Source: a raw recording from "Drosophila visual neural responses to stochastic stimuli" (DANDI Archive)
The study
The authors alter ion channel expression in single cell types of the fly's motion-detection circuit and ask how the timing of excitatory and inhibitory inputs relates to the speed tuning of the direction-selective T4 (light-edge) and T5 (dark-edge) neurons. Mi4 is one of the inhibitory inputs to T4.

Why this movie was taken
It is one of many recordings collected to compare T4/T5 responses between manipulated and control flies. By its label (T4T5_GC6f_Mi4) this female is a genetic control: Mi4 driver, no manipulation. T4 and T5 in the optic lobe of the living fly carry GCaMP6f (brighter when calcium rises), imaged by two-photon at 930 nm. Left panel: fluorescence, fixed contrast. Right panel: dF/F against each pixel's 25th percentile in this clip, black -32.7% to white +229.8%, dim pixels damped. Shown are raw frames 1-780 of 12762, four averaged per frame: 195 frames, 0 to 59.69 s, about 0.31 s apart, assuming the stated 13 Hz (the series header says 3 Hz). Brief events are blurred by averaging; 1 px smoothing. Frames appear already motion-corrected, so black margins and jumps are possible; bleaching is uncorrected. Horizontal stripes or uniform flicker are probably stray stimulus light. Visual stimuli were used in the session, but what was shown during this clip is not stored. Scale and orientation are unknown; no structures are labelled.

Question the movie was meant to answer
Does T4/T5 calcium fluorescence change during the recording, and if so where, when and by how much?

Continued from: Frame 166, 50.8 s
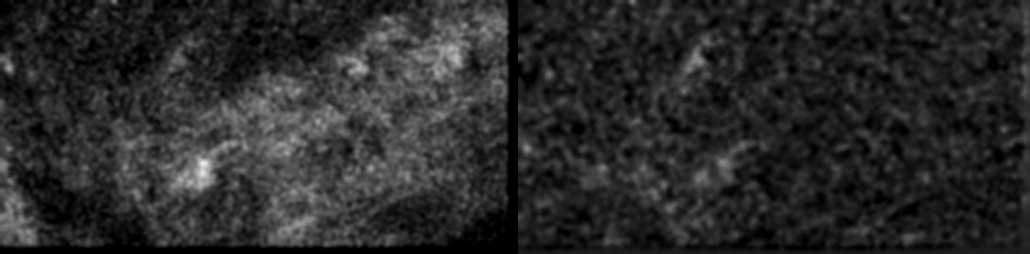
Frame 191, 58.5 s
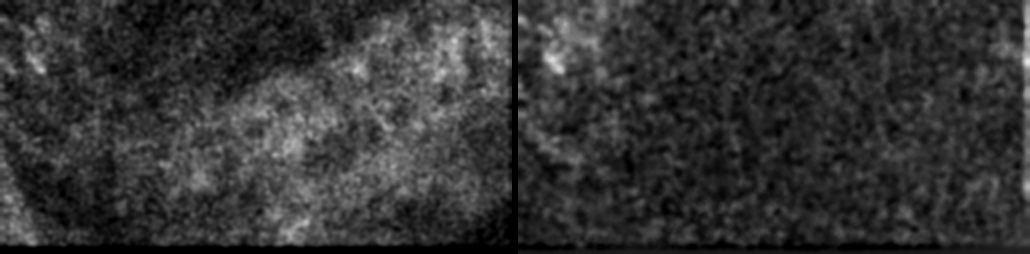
T4/T5 processes far outside the band, near the corner of the field beyond its lower end, probably take in calcium again after several quiet seconds. A faint rise there at 58.2 s becomes a compact cluster at 58.5 s, more than doubled over baseline and also brighter in fluorescence, with a weaker, diffuse rise around it and along the side border. The band stays flat. This is where the first sequence began and the third ended, and image shifts are small, so a sideways movement is an unlikely cause, though focus could contribute. The even glow has started to rise again from about 57.5 s, so another light edge, and T4, would fit.

Before this, the faint strip and the short branch persist to about 52.0 s and are gone by 53.2 s, while the band's lower-end spot sinks unevenly, from about 80% above rest to 40% or less by 55 s. That is too slow for GCaMP6f alone. Slowly cleared calcium or weak continued input may hold these sites up, as after the second sequence, and focus may account for part of the flicker.

The cells otherwise rest through 57.2 s; a weak patch outside the band at 56.6 s lasts about one frame.

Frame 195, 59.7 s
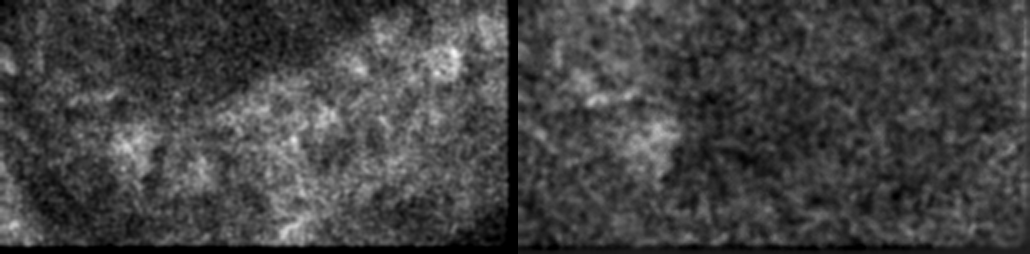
T4/T5 processes outside the band's lower end pass calcium activity toward the band, so the corner's rise probably did begin another sequence. The corner cluster weakens in place at 58.8 s and is nearly gone by 59.1 s. A thin neurite by the side border, already faintly visible, strengthens to a peak at 59.4 s, with a weak, diffuse rise at its band-facing end. By 59.7 s the neurite has dimmed, while a broad patch nearer the band and a short beaded process beside it have risen in both fluorescence and dF/F, about doubling over baseline. The band stays near baseline.

This inward order resembles the runs starting at about 9.5 and 22.8 s, and opposes those near 35 and 47 s. It repeats the first run most closely: the same corner, the same neurite and the same patch light up in the same order, and the even glow climbs again as it did then. A light edge returning in the first direction, driving T4 neighbours in turn, would fit, but the stimulus record is missing.

The image margin and band texture shift slightly, and the patch is seen in only one frame, so focus may contribute. The clip ends before showing whether the band itself responds.

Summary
T4 and T5 compare signals from neighbouring points in visual space. In other work, excitation from Mi1 and Tm3 and inhibition from Mi4, C3 and CT1 are arranged along the dendrite so that T4 responds most to one direction of motion [PMC5435463, PMC7069908]. Here the cells responded in five travelling episodes. From about 9.2 to 12.9 s and 22.8 to 25.2 s, activity passed from outside the band's lower end into it. From 33.8 to 36.3 s two parallel strips rose and activity then ran the other way, ending in the corner where the first episode began; from 46.5 to 49.2 s it again moved outward. At 58.2 s the corner rose and an inward run restarted. Signals outside the band mostly faded within a second or two, but the mid-band after the first episode and the band's lower end after the second and fourth decayed over several seconds. An even glow, equal in bright and dark tissue, rose during the first, third and fifth episodes and fell during the second and fourth. It is probably stray stimulus light, so light edges (T4) and dark edges (T5) moving first one way, then the other, would explain the order. The stimulus record is missing.

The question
Yes, very probably: calcium fluorescence changes locally and mostly briefly. The largest rises, at 11.1 to 11.4 s outside the band's lower end, 23.4 s beyond it, and 35.7 to 36.3 s at or near the field's edge, exceed the top of the dF/F scale, so they more than triple over baseline, probably reaching about fivefold or more. Mid-band fluorescence nearly doubles at 12.9 s; the lower edge (25.2 s), inner strip (34.5 s) and upper edge (46.8 s) at least double. A patch outside the band about doubles at 59.7 s. The slow whole-field rises, about 55% on average at 13 s and 43% at 40 s in the dF/F map, are not calcium; they make quiet cells look raised and the band look flat. Frames near 7, 32 and 56 s show rest. Exact amplitudes remain uncertain because of this glow, focus changes and saturation. One control clip cannot show Mi4's role.

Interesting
1. The glow's rises and falls recur at nearly the same times in four other control flies, and in three of them local activity clusters at those times too. A shared stimulus is therefore far likelier than an internal rhythm. My confidence is high for the timing in frames and moderate for the reading as light and dark edges. Stimulus logs, or a recording with the display on and the laser off, would test it.

2. Sites seem to differ in preference. The strip outside the band's upper edge responds about three times or more over rest in the outward runs but weakly in the inward ones, while the cluster beyond the lower end gains about three times more in the first, inward run than in the third. They may be lobula plate layers with different preferred directions. My confidence is low to moderate, with one or two passes each. T4-only or T5-only drivers and repeated four-direction edges would separate these.

3. The band's lower end keeps its signal for several seconds after both dimming episodes, and the mid-band does so after the first brightening. Continued drive, slow calcium clearance or focus could each do this. My confidence is moderate that the persistence is real, low for the cause. Volumetric imaging with a calcium-insensitive reference fluorophore would decide.

